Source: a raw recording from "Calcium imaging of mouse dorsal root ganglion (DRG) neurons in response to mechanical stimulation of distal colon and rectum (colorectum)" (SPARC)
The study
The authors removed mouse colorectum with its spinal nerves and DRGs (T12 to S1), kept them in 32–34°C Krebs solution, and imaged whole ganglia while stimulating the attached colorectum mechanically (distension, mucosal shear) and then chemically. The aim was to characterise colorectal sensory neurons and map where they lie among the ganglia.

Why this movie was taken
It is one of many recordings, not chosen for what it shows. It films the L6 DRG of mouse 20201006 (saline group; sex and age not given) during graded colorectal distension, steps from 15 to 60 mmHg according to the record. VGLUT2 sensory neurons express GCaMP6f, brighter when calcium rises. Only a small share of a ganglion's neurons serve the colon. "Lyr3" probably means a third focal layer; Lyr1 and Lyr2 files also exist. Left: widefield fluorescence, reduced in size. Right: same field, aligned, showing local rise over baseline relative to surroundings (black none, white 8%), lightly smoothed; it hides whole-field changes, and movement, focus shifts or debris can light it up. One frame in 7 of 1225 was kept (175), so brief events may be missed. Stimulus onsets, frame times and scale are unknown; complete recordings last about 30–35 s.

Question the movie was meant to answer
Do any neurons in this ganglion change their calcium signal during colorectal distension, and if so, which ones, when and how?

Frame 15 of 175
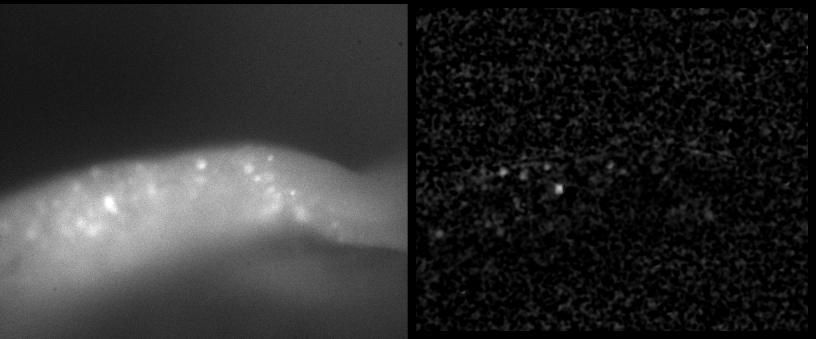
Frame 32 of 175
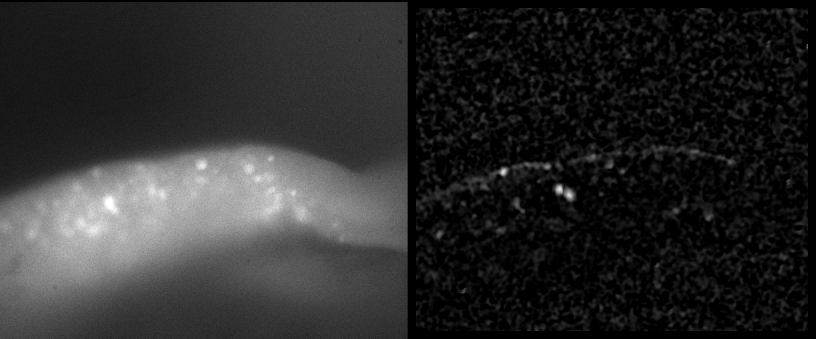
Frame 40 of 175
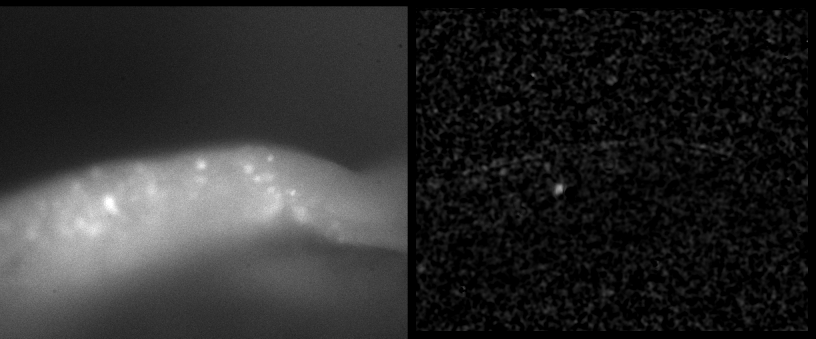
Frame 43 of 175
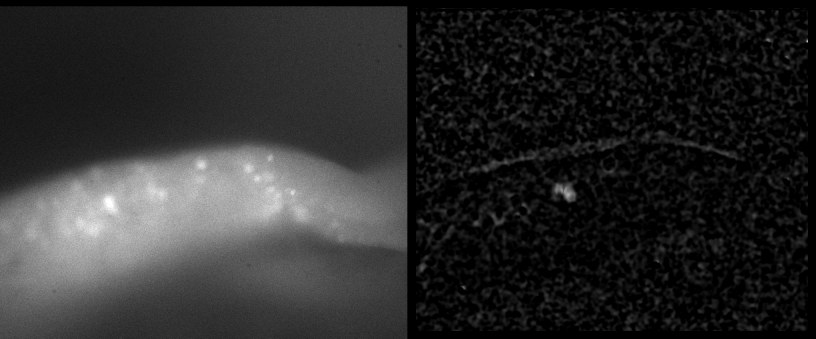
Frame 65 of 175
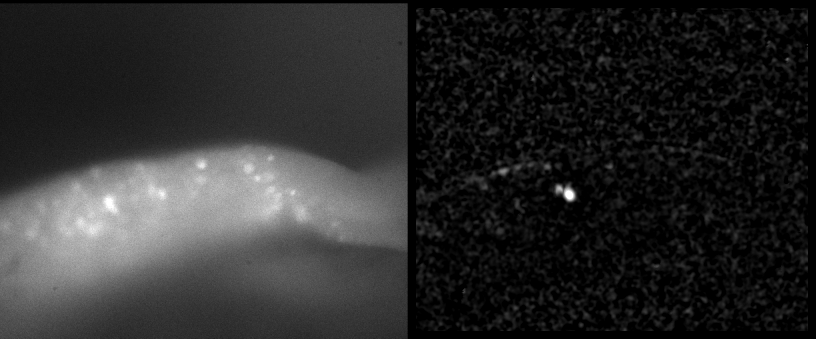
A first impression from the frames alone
One neuron takes up and clears calcium in step with the ganglion's repeated displacements. Seen: this soma rises from about frame 9, 41 and 75, just after the ganglion shifts at 8, 40 and 73. It falls from about 35, 68, 100 and 132, just after the returns at 32, 65, 97 and 130. It keeps rising or holding while the tissue lies still, and its touching partner does not copy it. Knowledge: sustained spiking under stretch gives a maintained GCaMP signal in slowly adapting colorectal afferents. Inference: it is probably a low-threshold, slowly adapting distension afferent. Pressure was not recorded, and the pull on the nerve could itself excite the cell.

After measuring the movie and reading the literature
One ganglion neuron tracks repeated colon distension
In a mouse sensory ganglion still wired to the colon, one nerve cell's calcium signal rose after 7 of 8 tissue shifts in two recordings, and fell after all 8 shifts ended, as expected of a stretch-sensing colon neuron, but a third recording showed almost no response at the same place.

What could not be tested comes first. No pressure trace is available, nobody pulled the nerve without distending the gut, this cell has no shear recording, and only one frame in seven was kept. Cause is therefore inferred. One result also goes against the claim: at the matching place in a third recording, Lyr1, there is no sustained response to any of four displacements.

In this movie the ganglion is displaced four times, further each time. One soma near the rim, B, brightens during displacements and dims between them. Each displacement also changes focus, and many somata step abruptly. Judging only periods when tissue is still, B rises after 3 of 4 displacements, beyond all but two of 1,078 control points in the first and beyond all in the next two. It falls after 4 of 4, beyond every control. After the fourth displacement it shows no fresh rise, and it sags late in the third hold. Its touching partner does not copy it.

Lyr2 films the same ganglion at another depth. Landmarks place B within one pixel of a responder. There it rises after 4 of 4 displacements, beyond all 999 controls, and falls after 4 of 4, though less distinctly in the second rest (14 controls beyond). Displacement sharpens Lyr2 but blurs Lyr3, so one focus artefact cannot brighten B in both. In Lyr1 there is one clear brief transient, just after a late first displacement. The total is 7 of 8 rises in two recordings, 7 of 12 in three.

Averaging or preparation could not easily produce this. The traces come from the deposited fluorescence, reduced and aligned but not smoothed in time; controls had the same processing. Keeping one frame in seven could hide brief firing, and widefield light from other depths could dilute amplitudes.

The best explanation is a distension-sensitive colorectal afferent, about 0.85 likely. Published protocols use four 5-second pressure steps and define low-threshold muscular neurons as responding to all four. B responds from the first displacement in two recordings, but class and mechanism remain untested. Sustained firing is plausible only: two Lyr2 holds are flat or falling, decay outlasts the rests, and the source paper warns against reading firing from large transients. Traction on the nerve remains possible.

Such neurons are known: Guo 2019 classified 791 and Bian 2021 another 456. Another mouse's L6 movie has two comparable but not identical cells among five spots checked. What is left as new is one cell's uneven response across three recordings, and depth or stimulus timing may explain that. The finding is sound for one cell, and expected.

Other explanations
1. Movement or focus artefact (about 0.03). For: sharpness and many somata step at every transition; nothing sustained in Lyr1. Against: still-period changes up to z 32 beyond all controls; same polarity with opposite focus direction. It does explain the rises just at the returns (32, 65, 97, 130) and part of the low step-4 level.
2. Traction on nerve or ganglion excites the cell, not the gut wall (about 0.08). For: B follows displacement, and pressure is not logged, so they are inseparable here. Against, weakly: step 4 moves the ganglion most and gives no fresh rise in Lyr3; other cells prefer other steps (Lyr1 x 189, y 167 mainly steps 3-4).
3. Spontaneous firing by coincidence (about 0.02). For: unprompted or delayed activity exists, such as A rising 13 points after the last step in Lyr1. Against: 7 of 8 rises and 8 of 8 falls in two recordings.
4. Light from A (below 0.01). Against: A does not share the pattern.
5. Phasic firing plus slow calcium clearance, a rival to slow adaptation within the main explanation, not to distension sensitivity (about 0.4 against 0.6 for sustained firing). For: decay constant about 24-28 frames, longer than the rests; flat or sagging holds in Lyr2; brief transients in Lyr1. Against: B climbs throughout most of Lyr3 holds 1 and 2. Not decidable without spikes.
6. In Lyr1 the cell is out of focus or its step arrived differently, rather than silent: untested. The first and third displacements came late there.

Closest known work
PMC6513768 (Guo 2019; opened), the nearest: same group, mouse line, L6 DRG and 15-60 mmHg 5-s steps; 791 neurons, 34% of L6 afferents low-threshold muscular; the Figure 3B caption describes GCaMP responses to graded distension. Same: kind of cell and response. Differs: no individual cell followed across focal layers in the text read. What is left as new: only that one cell's response differs between three recordings, which depth and stimulus timing may explain.
PMC7991386 (Bian 2021; opened): same preparation and displacement problem, 456 colorectal neurons, same classes. Differs: this mouse or cell not identifiable in the text read.
PMC4569744 (not opened; title and opening only): deforming neurites and somata can excite cultured enteric neurons; a lead for the traction rival, in another cell type.

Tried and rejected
Right-panel intensity as the measure: clipped, smoothed, contaminated by focus; replaced by raw soma over surround. Grading with displacement: not found. Partner A as copy or bleed source: rejected. My first claim that Lyr1 supports the timing was too strong: one transient is clear (frames 26-28, z 5.4, 0.1% of controls beyond), one moderate (115-117, z 3.5), others z 1.8-2.3, and still-period windows show no step response. My claim that Lyr2 alone defeats focus was also too strong, since focus brightens somata there too. Layout split of the two other-mouse movies in a check was wrong (panels are stacked); redone in a check. The one-factor focus correction is rough and no conclusion rests on it alone. No later paper from this dataset found.

